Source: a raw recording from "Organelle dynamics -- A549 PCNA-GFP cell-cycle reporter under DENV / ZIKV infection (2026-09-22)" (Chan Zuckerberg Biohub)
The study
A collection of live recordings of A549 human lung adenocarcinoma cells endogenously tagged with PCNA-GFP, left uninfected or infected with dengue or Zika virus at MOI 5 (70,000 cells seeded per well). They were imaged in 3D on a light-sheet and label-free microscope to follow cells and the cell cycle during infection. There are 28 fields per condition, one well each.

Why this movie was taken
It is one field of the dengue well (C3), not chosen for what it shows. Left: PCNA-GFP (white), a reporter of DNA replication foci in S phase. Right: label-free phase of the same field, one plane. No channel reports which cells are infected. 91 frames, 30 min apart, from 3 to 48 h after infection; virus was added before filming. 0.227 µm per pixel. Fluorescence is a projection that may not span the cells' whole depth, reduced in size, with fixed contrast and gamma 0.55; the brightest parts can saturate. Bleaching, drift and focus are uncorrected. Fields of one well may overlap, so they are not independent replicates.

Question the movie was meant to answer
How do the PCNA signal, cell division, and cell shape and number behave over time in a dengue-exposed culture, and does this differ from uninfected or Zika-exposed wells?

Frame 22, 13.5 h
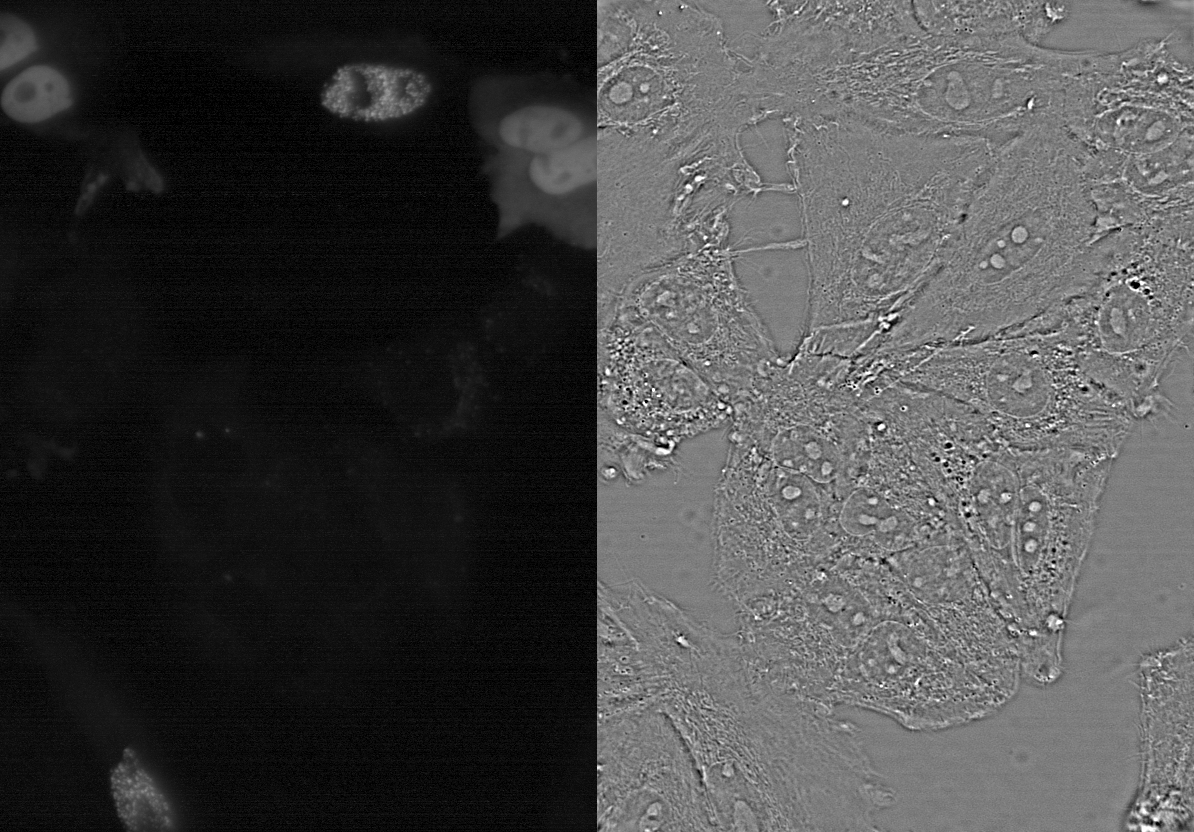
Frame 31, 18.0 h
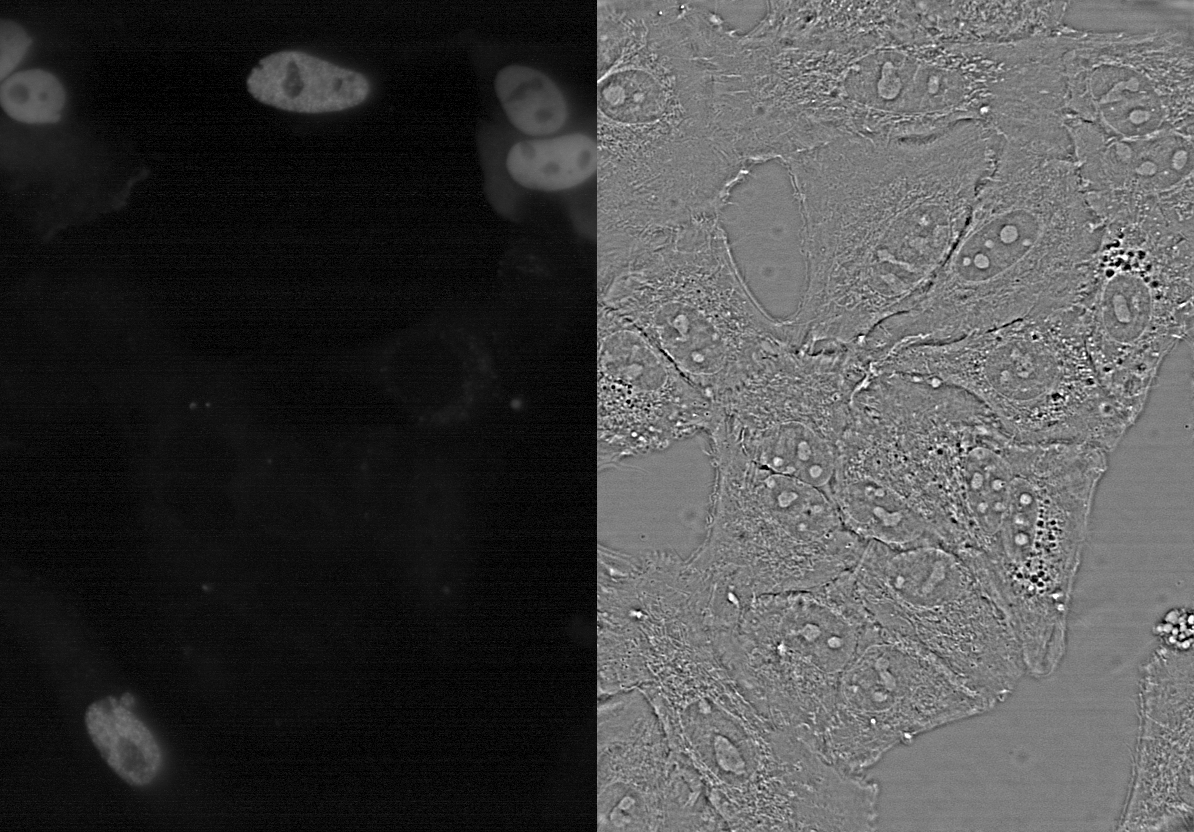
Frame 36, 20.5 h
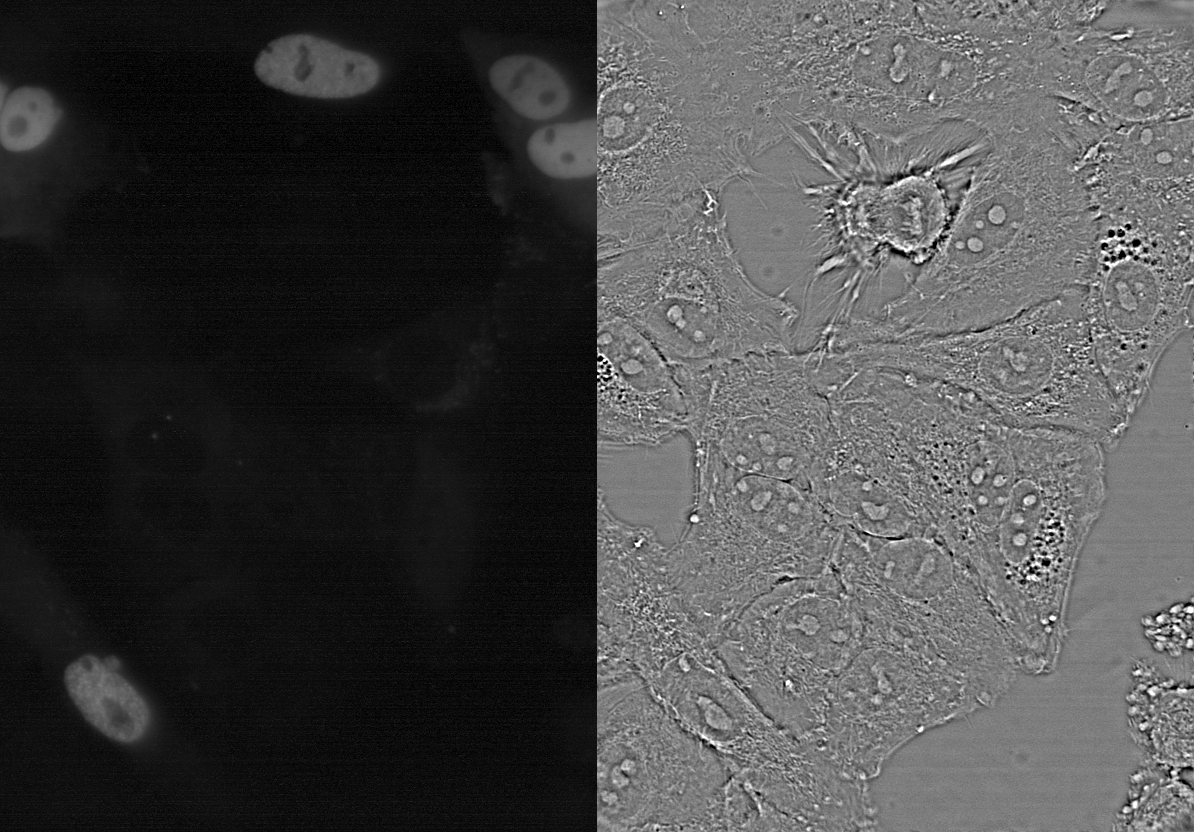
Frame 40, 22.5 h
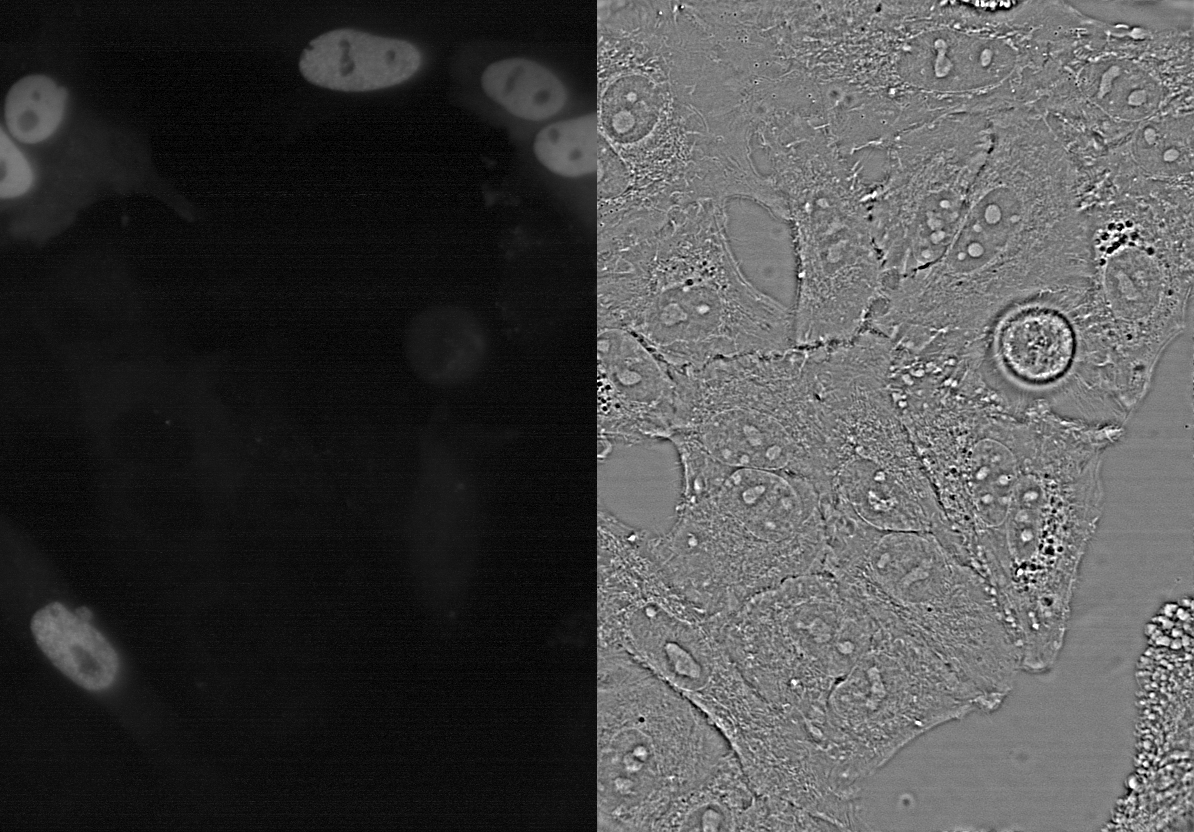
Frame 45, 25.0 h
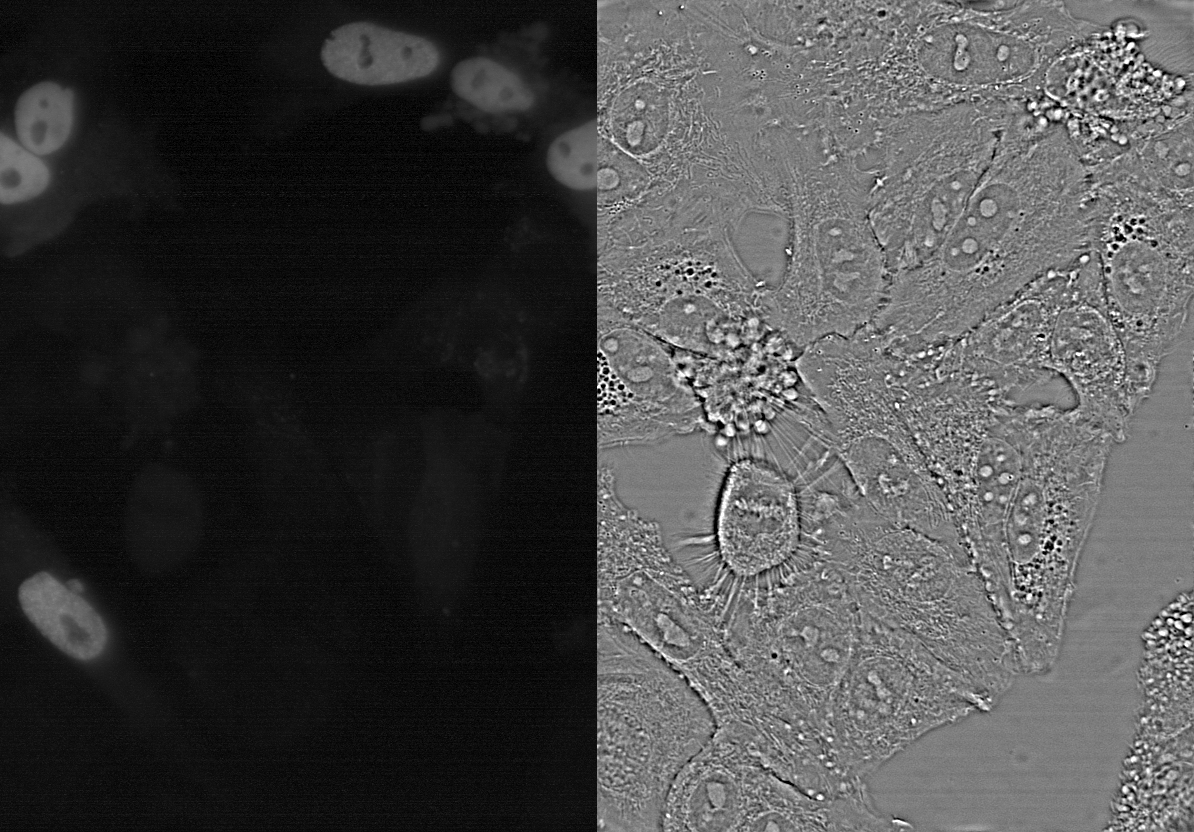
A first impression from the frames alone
After 12.5 h the tagged cells stop cycling while untagged neighbours keep dividing. Seen: the only tagged division is at 10.0 h, and no tagged nucleus in view starts new foci after 12.5 h. The remaining tagged nuclei at the top and upper left stay smooth to the end, and the two tagged daughters die. Over the same period untagged cells round and divide repeatedly between about 20 and 45 h. Inference: the culture is a mosaic, and the reporter-bearing minority may not represent it. GFP-sensitised light damage, clonal differences or a mildly impaired tagged PCNA could mimic a viral arrest. The number of tagged cells is very small, so chance is possible.

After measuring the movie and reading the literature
DNA copying starts, then fails, with dengue
In three fields of one dengue-exposed well, none of 8 marked cells that newly began copying their DNA was seen to finish and divide (6 lost their replication spots and 2 broke up first), whereas 7 of 7 followed in two uninfected fields finished and divided, so the marker and the light alone do not explain the stop.

Missing tests come first: one well per condition, no infection marker, no EdU or DNA content, no phase-only dengue well, and no counted tagged/untagged ratio in mock. Cause is therefore untested.

The first reader saw that bright PCNA-GFP cells stop cycling after 12.5 h while neighbours without nuclear signal keep dividing. In this field that is essentially what the pixels show. One tagged cell divides at 10 h and both daughters break up at 25-27.5 h; two others gain foci at 12.5 h and are not seen to divide. Untagged cells divide about 10-12 times from 20 to 44 h. With so few tagged cells the field alone could be chance (P 0.08-0.22).

It is not true of the dengue well that tagged cells stop entering S after 12.5 h: entries occur at 14.0, 17.5, 17.5 and 20.0 h in two other fields, and tagged cells already replicating divide as late as about 16 h.

What differs is what follows S entry. Seven of seven followed entries in two mock fields held their foci, coarsened into bright late-S foci 12-22 h after onset, then divided. Of eight followed in three dengue fields, none reached late S or divided: six faded to a smooth nucleus in about 3-9 h and two broke up while still spotted. Contrary details: one of the six held a normal-looking plateau for about 8 h, one briefly regained texture and later rounded ambiguously, and one was followed for only 21 h. The Zika field is mixed, with persistent foci, so the claim is confined to this dengue well.

Intensity stayed stable and nucleoli visible, so bleaching and focus are unlikely causes, though a projection that misses part of the nucleus could hide some foci. Gamma and fixed contrast cannot produce opposite time courses in the two wells.

This changes the interpretation. The mosaic is real and the caution that tagged cells may not represent the culture stands. Tag or light alone does not explain the arrest, because tagged mock cells cycle. Light sensitising exposed cells, or a more permissive tagged clone, remains possible and would explain why untagged neighbours go on dividing.

The nearest paper opened, proteomics of dengue-infected A549 at the same MOI, found cell-cycle proteins falling at 28 h and inferred a G2/M or mitotic block. What may be new is the single-cell timing before late S. Decisive tests: all 28 fields per well with the archive's tracks, replicate wells, an infection marker, EdU in tagged and untagged cells, and a phase-only dengue well.

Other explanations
(1) Chance in few cells: enough for the main field alone (P 0.08-0.22); less so for 0/8 versus 7/7, but clustering weakens that; about 10%. (2) GFP/light damage or impaired tagged PCNA by itself: against, 7/7 followed tagged mock entries finish S and divide under the same stated acquisition; about 5%. (3) Virus plus light or tag sensitisation, so that only tagged cells arrest: fits the tagged/untagged divergence, untested; about 25%. (4) Clonal difference (tagged cells sit in patches and may be more permissive or checkpoint-competent): untested; about 30% as a contributor to the divergence. (5) Well effect (C3 versus C2 health or density): not excluded with one well each; about 20%. (6) Focus, projection or bleaching: under 5-10%; intensity is stable while the index falls, nucleoli stay visible, and neighbours change at different frames, but a projection not spanning the nucleus could hide foci in a cell that thickens. (7) S completed quickly: against, no late-S pattern and no division for about 24-36 h in most of the six faders. (8) Foci at onset are DNA-damage or repair foci rather than S entry: not tested; the onset resembles mock S entry.

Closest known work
Nearest opened: PMC3966871, DENV-2 in A549 at MOI 5, 28 h, 100% infected by IFA; cell-cycle and mitotic proteins fall (PLK1, AURKA/B, CCNB1, CDK2, CDK4, TOP2A) and the authors infer a G2/M or mitotic block; they note few reports and that Helt and Harris 2005 saw no cell-cycle effect in Huh-7 or C6/36. Same cell line and MOI (serotype here not stated). Left as new: single-cell timing, with loss of PCNA foci before late S, and the tagged/untagged divergence.
PMC5464964 (opened): endogenous mRuby-PCNA as cycle reporter, kinetics like the untagged allele. Same kind of tool; no virus.
Not opened (openings only): PMC11311332 and PMC3447815, live PCNA/replication imaging; PMC9937006 (coronavirus IBV) and PMC9235186 (duck hepatitis A virus), S-phase arrest in bulk by RNA viruses; PMC5966567, Japanese encephalitis virus G1 arrest with CHK2; PMC9606669, Zika and DNA breaks; PMC10620154 and PMC12738901, light-induced mitotic effects, supporting the light rival in principle.

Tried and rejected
Foci index pooled over all objects: contaminated late in dengue by apoptotic fragments, so replaced by single-cell tracks. On rechecking against the images, the automatic tracks of C and Top in field_C_3_0008 continue to frame 91 only because the tracker jumped to neighbours after those cells broke up at about frame 30; their later index values are discarded, and an earlier count of 8 of 8 faders is corrected to 6 of 8. One dengue nucleus (BL1, same field) was dropped because its onset was ambiguous (index 0.20-0.27 until about 21 h, then smooth, no division seen); it would be a long persistence of foci, not a quick fade. Zika tracks were followed but not all checked for jumps; Z1 rises to 0.46 at 12-14 h, which may be late S or a tracking jump, and Z3 keeps foci for 15 h, so the quick fade is not claimed for Zika. A check gave no pictures (limit reached), so tagged/untagged denominators could not be checked for field_C_3_0008, field_C_2_0008 or the Zika field. Death rates by tag were not compared.

